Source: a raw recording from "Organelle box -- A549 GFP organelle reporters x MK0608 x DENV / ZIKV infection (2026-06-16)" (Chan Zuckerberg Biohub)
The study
Live human A549 lung adenocarcinoma cells carrying one GFP organelle marker and one mCherry virus reporter were filmed in 3D by spinning-disk confocal, with or without dengue or Zika virus, and with MK-0608 (an inhibitor of viral genome replication) or its solvent DMSO.

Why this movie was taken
It is one of 16 fields from the Zika virus plus 30 uM MK-0608 condition (well D4); companions are Zika with DMSO and uninfected with DMSO or MK-0608. Top left: GFP-SEC61B (endoplasmic reticulum), maximum projection that may miss part of the cell depth. Top right: label-free phase, one plane. Bottom left: mCherry pAL17, a Zika translocation sensor; from general knowledge, such sensors sit on the ER and move into the nucleus once cut by the viral protease. Bottom right: merge, GFP green, mCherry magenta. Four frames, at 0, 6, 12 and 18 h after the first; filming began a few hours after virus was added, dose not given. 0.353 µm per pixel. Gamma 0.7, fixed contrast; bright parts can saturate. No bleaching, drift or focus correction. Cells can move, divide or detach unseen between frames; fields may overlap.

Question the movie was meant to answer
In Zika-exposed cells given MK-0608, do the sensor's location, the ER or the cells change over 18 h, and how does this compare with the other conditions?

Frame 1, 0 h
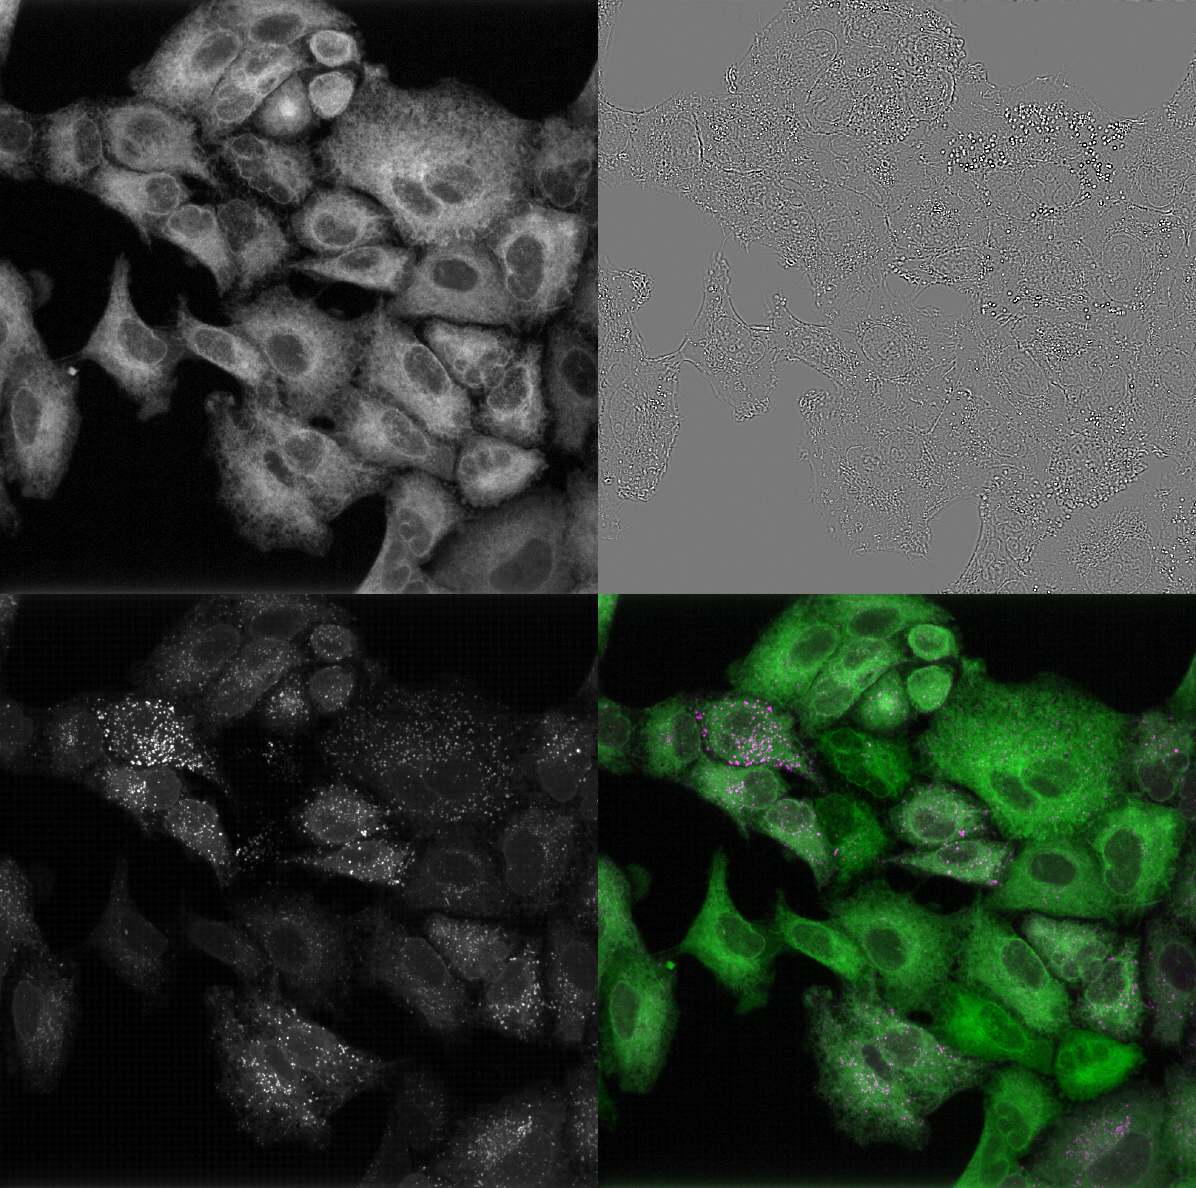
These A549 epithelial cells carry a built-in readout of Zika infection. Zika is a positive-strand RNA virus, so its incoming genome is translated directly at ER translocons, of which SEC61B is a subunit. The polyprotein it yields includes the NS2B-NS3 protease, and in other studies replication then remodels ER membranes into vesicle packets. The pAL17 sensor should stay on the ER until that protease cuts it and frees mCherry to enter the nucleus, as a similar dengue reporter does [PMC9640912]. MK-0608, a nucleoside analogue, blocks the viral polymerase, so only the few incoming genomes should make protease. The test is whether sensor and ER stay at rest.

Now the ER looks mostly ordinary: SEC61B traces nuclear envelopes and a network that is dense around nuclei and thins toward spread edges. One compact cell near the giant binucleate cell already holds a dense SEC61B spot, so an ER patch alone does not prove infection. The sensor is mostly cytoplasmic, with faint ER-like haze and nuclear rims in some cells; nuclei carry about 0.7 times the signal of the surrounding cytoplasm and none exceeds it. Its bright puncta are probably lysosomes or aggregates holding mCherry; they vary greatly between cells, as uneven expression would, and uninfected cells have them too. The cells form an attached, incomplete sheet with some lobed or multiple nuclei and a few compact, rounded cells. This early, an unfilled nucleus cannot separate drug block from infection that has not yet progressed, or from uninfected cells.

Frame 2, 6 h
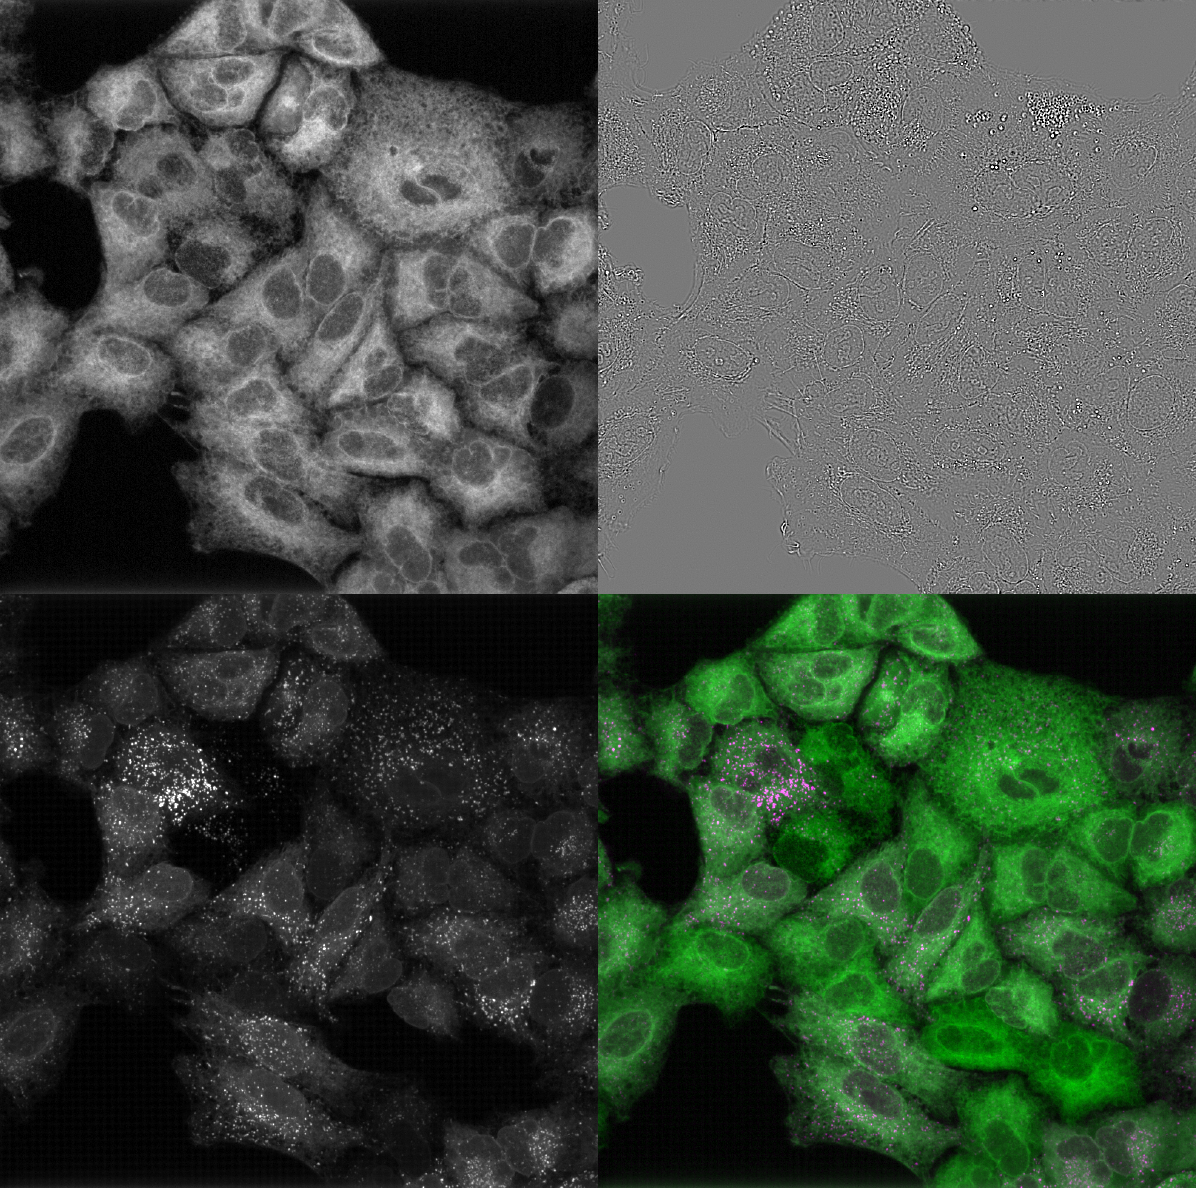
The cells mainly move and spread over these 6 h, with no clear sign of the viral protease at work. They close much of the central gap and make new contacts, covering about 77% of the field where they covered 64%. The two rounded cells beside the giant binucleate cell are no longer seen as such; flatter cells lie there now, so they probably respread, perhaps after division, though exchange by migration is possible. A compact cell with a dense SEC61B spot remains beside them. The giant cell keeps its two abutting nuclei, and most of its phase-dense granules, scattered through the cell before, have gathered near its free edge.

The sensor remains mostly cytoplasmic and punctate. A few nuclei carry sensor signal level with the surrounding haze, but none clearly exceeds it, so this is weak evidence for cleavage. Several cells, including two beside the most puncta-rich one, have almost no sensor and cannot report infection. SEC61B still forms networks and nuclear rims. Next to the giant cell, one cell packs dense SEC61B into the hollow of an indented nucleus, yet that nucleus is unfilled; this could reflect cell thickness or early ER remodelling. The scene fits MK-0608 block, but also slow or absent infection.

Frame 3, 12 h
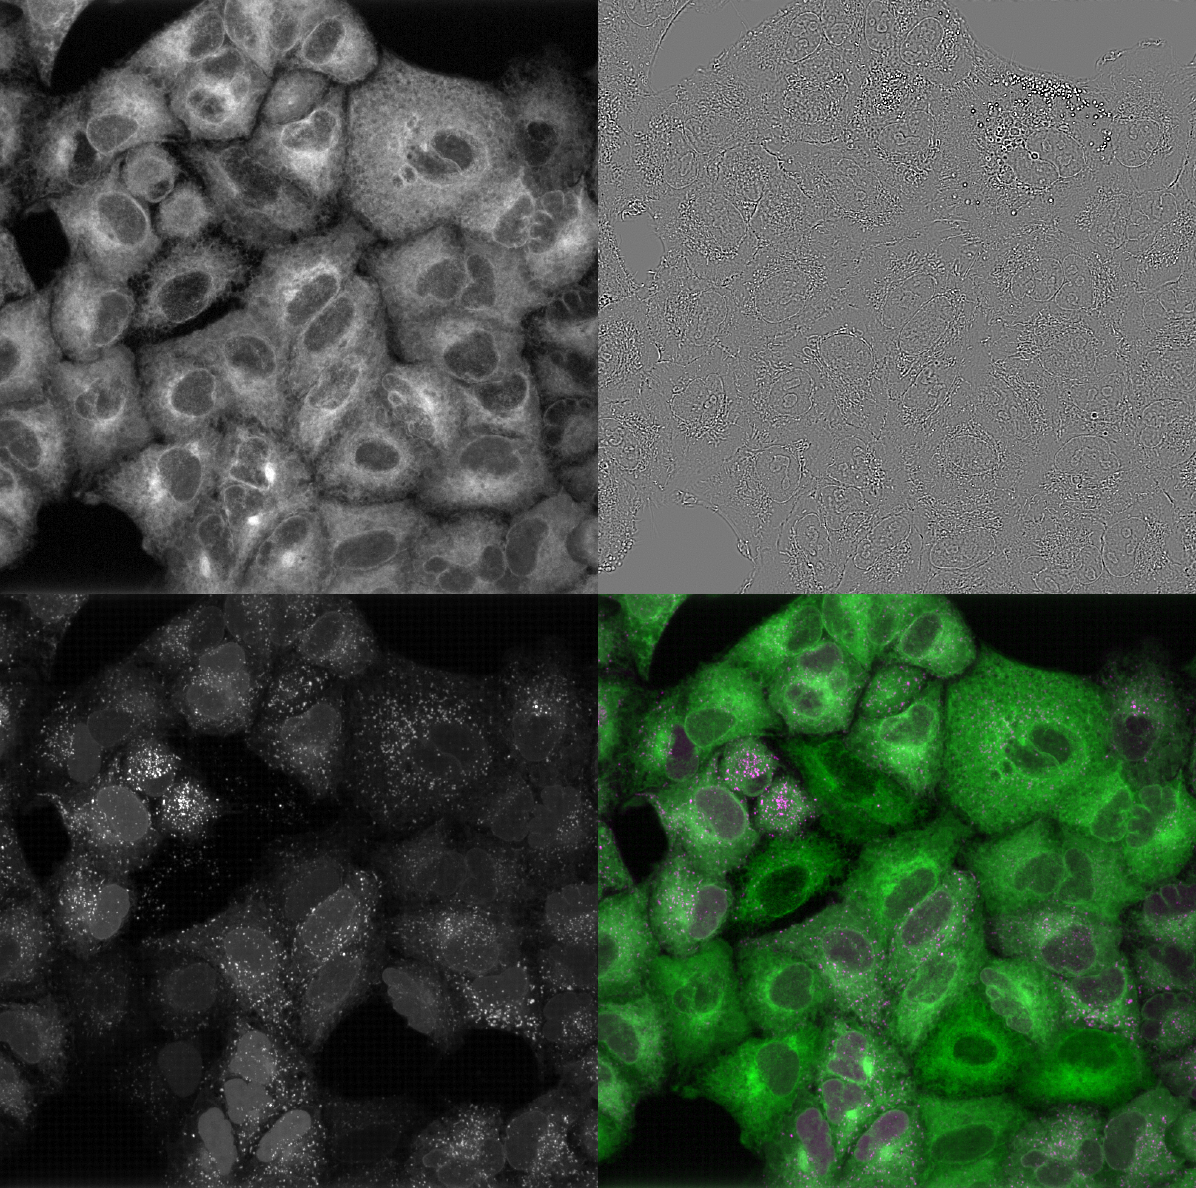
Zika protease is now probably active in a subset of cells despite MK-0608. Near the lower gap, four neighbouring nuclei fill with sensor above their cytoplasm, as cleavage and nuclear import would produce; no uninfected nucleus measured, with or without drug, fills this way. Each of these cells also has a compact, bright SEC61B clump beside its nucleus, resembling the ER-rich compartments that gather viral proteins and double-stranded RNA in other Zika-infected cells [PMC10754076]. A sensor-poor neighbour shows a similar ER patch and a faintly filled nucleus. Several nuclei elsewhere fill more weakly, mostly without such dense clumps, while at least one cell beside the giant cell has a dense ER patch and an unfilled nucleus, so the order of cleavage and remodelling is not settled. Incomplete polymerase inhibition could explain the activity. In two Zika fields given DMSO, strongly filled nuclei already occupy about 5–8% of the cell area at this time, against about 1% here, so the drug probably delays or reduces infection.

The most puncta-rich cell is replaced by two compact, equally puncta-rich cells, probably its daughters. The four filled cells may likewise descend from the two sensor-bearing cells previously there, but migration could also have brought them together. The giant cell remains attached. Many of its granules stay at the free edge, but SEC61B-rimmed vacuoles roughly 2–4 µm wide, matched by phase-visible vesicles, have appeared beside its nuclei; its nuclei stay unfilled, so this looks like stress or vesicle traffic rather than clear infection.

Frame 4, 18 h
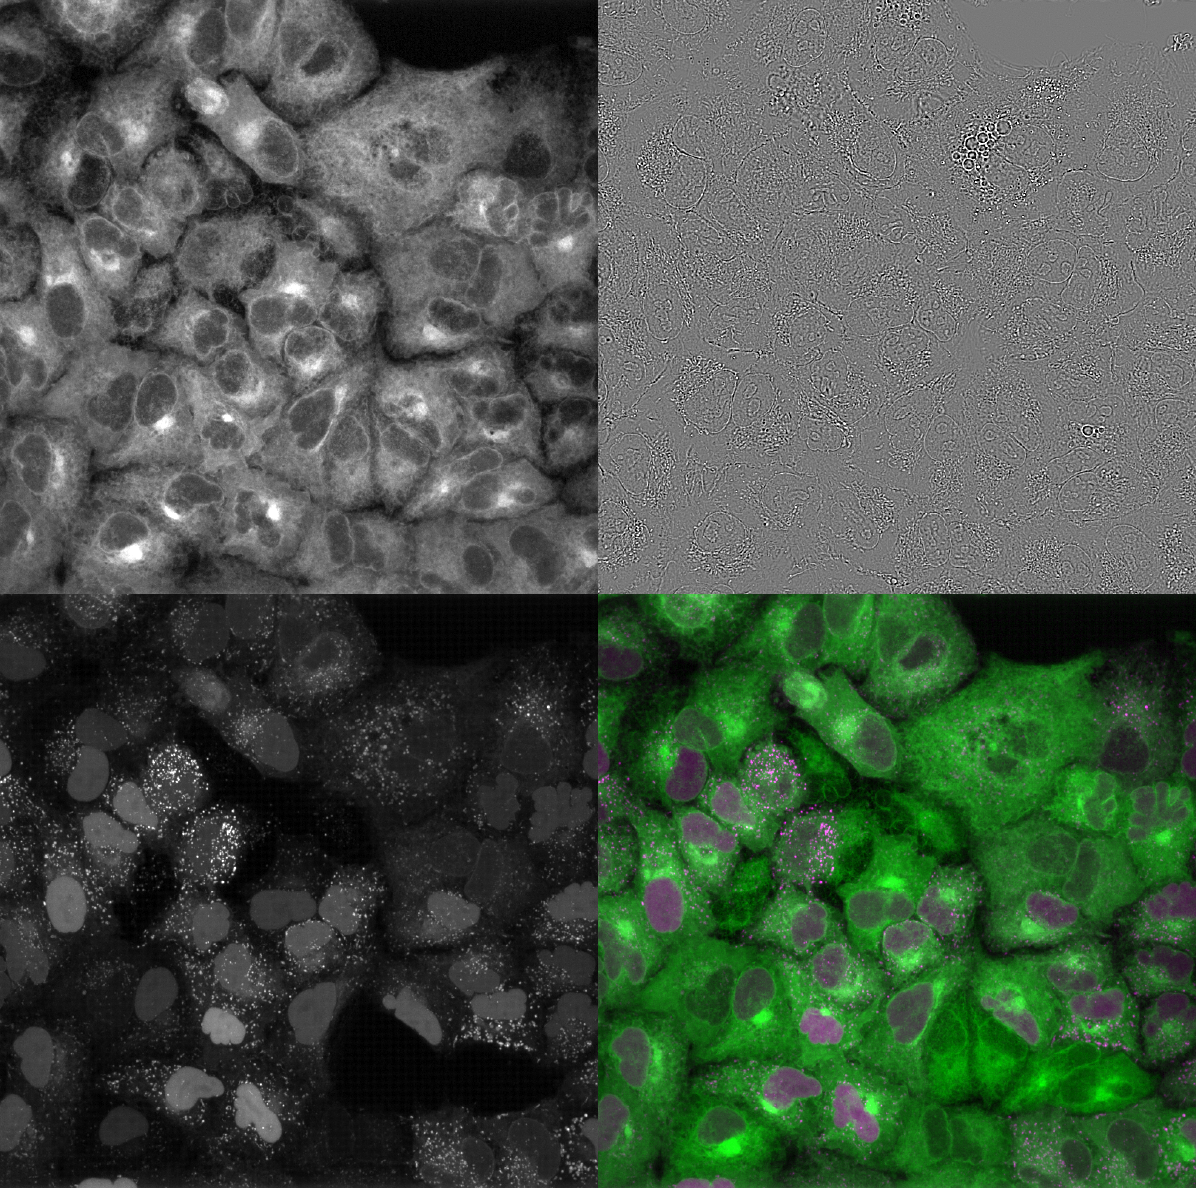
Zika protease activity and ER remodelling now probably extend through much of the sheet, so MK-0608 has not held these cells at rest. Of 41 nuclei sampled, 21 hold more than 1.5 times the sensor of their cytoplasm, against 4 of 34 at 12 h, and most of those cells gather SEC61B into a dense patch beside the nucleus. Uninfected cells crowd just as much without such filling or patches, with drug or DMSO, so neither crowding nor the drug alone explains the change. Several nuclei are indented or kidney-shaped around the patch, which fits membrane collecting there, but lobed nuclei also occur before filling and in uninfected cells. Clumps are now common where several nuclei filled only weakly at 12 h, though 6 h gaps prevent firm cell tracking. Some sensor-poor cells also have clumps, so sensor alone undercounts affected cells.

The response is uneven: the giant cell and a flat binucleate neighbour keep dispersed ER and unfilled nuclei. In the giant cell, larger vesicles crowd beside the nuclei and few granules remain at the edge. The two puncta-rich cells have spread, their nuclei only about level with the cytoplasm, so puncta do not track strong cleavage. Late-progressing first infections or spread from neighbours could explain the increase. The cells close the lower gap and cover about 94% of the field, without obvious widespread death. Zika fields given DMSO show about twice the strongly filled area, and reached a similar level 6 h earlier, so the drug probably slowed infection without stopping it.

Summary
Zika genomes are translated at the ER, so the viral protease appears where the sensor sits. Cleavage should send mCherry into the nucleus, while replication gathers ER membrane beside it [PMC10754076]. MK-0608 should stop genome copying and keep protease low.

At 0 h the A549 cells form an incomplete sheet with SEC61B mostly in dispersed networks and nuclear rims, and sensor mainly in cytoplasm and puncta. By 6 h cells have spread and closed gaps, but no nucleus clearly exceeds its cytoplasm. At 12 h four neighbouring nuclei fill with sensor beside compact SEC61B clumps, and several others fill weakly. By 18 h about half of the sampled nuclei are filled, and juxtanuclear ER patches occur through much of the sheet. Some cells, including the giant one, keep dispersed ER and unfilled nuclei. The simplest reading is protease activity and ER remodelling progressing despite the drug, but later and less than without it, and without obvious widespread death.

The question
Largely answered for these fields. Sensor location and ER both change: little at 6 h, in a subset at 12 h, and widely at 18 h, while the cells crowd and remain attached. A second field of the same well behaves alike, with few strongly filled nuclei at 12 h and many at 18 h.

In one uninfected field each with DMSO and MK-0608, no sampled nucleus fills by 18 h and dense ER patches become rarer as cells crowd. The changes therefore need virus; crowding or drug alone does not produce them. In two Zika fields with DMSO, strongly filled nuclei cover about 5–8% of cell area at 12 h and 9–12% at 18 h, against about 1% or less and 4–5% with MK-0608. ER clumps are also larger, and blebs and shrunken cells appear in the DMSO fields. The drugged sheet expands from 64% to 94% of the field, much as the uninfected DMSO sheet does.

MK-0608 thus probably delays infection by roughly 6 h or lowers it, but does not block it. In Vero cells, 22 µM cut Zika RNA about 50-fold, and potency fell when it was added later than about 10 h [PMC4862633]; time of addition here is not given. One well per condition, differing starting density and sensor level, and sensor-poor cells limit the size of the claim. Viral RNA was not measured.

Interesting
1. The order of cleavage and ER clumping is unresolved. At 12 h several nuclei fill weakly without dense clumps, yet a cell beside the giant one shows a dense ER patch at 6 and 12 h with an unfilled nucleus. Protease may act before membrane gathers in most cells, or compact cells may simply look dense. Confidence is low, because cells cannot be tracked firmly. Image every 15–30 min, then stain for NS3 and double-stranded RNA.

2. The giant cell and its flat binucleate neighbour stay unfilled with dispersed ER. In the giant cell, phase-dense granules gather at the free edge (6 h) and many stay there at 12 h, while separate, larger SEC61B-free vacuoles appear beside the nuclei at 12 h and crowd there at 18 h. Large cells might resist infection, dilute protease or simply have been missed by virus; the granules could be lipid droplets or endolysosomes. The difference is clear, its cause uncertain. Stain for viral antigen, lipid and LAMP1, scoring many cells by size.

3. The two puncta-rich cells, probably sisters, have nuclei only about level with their cytoplasm at 18 h. Sensor held in lysosomes or aggregates may be unavailable for cleavage, or these cells may be uninfected; uninfected fields also contain such cells. Confidence is low. Combine LAMP1 and NS3 staining with mCherry blots.

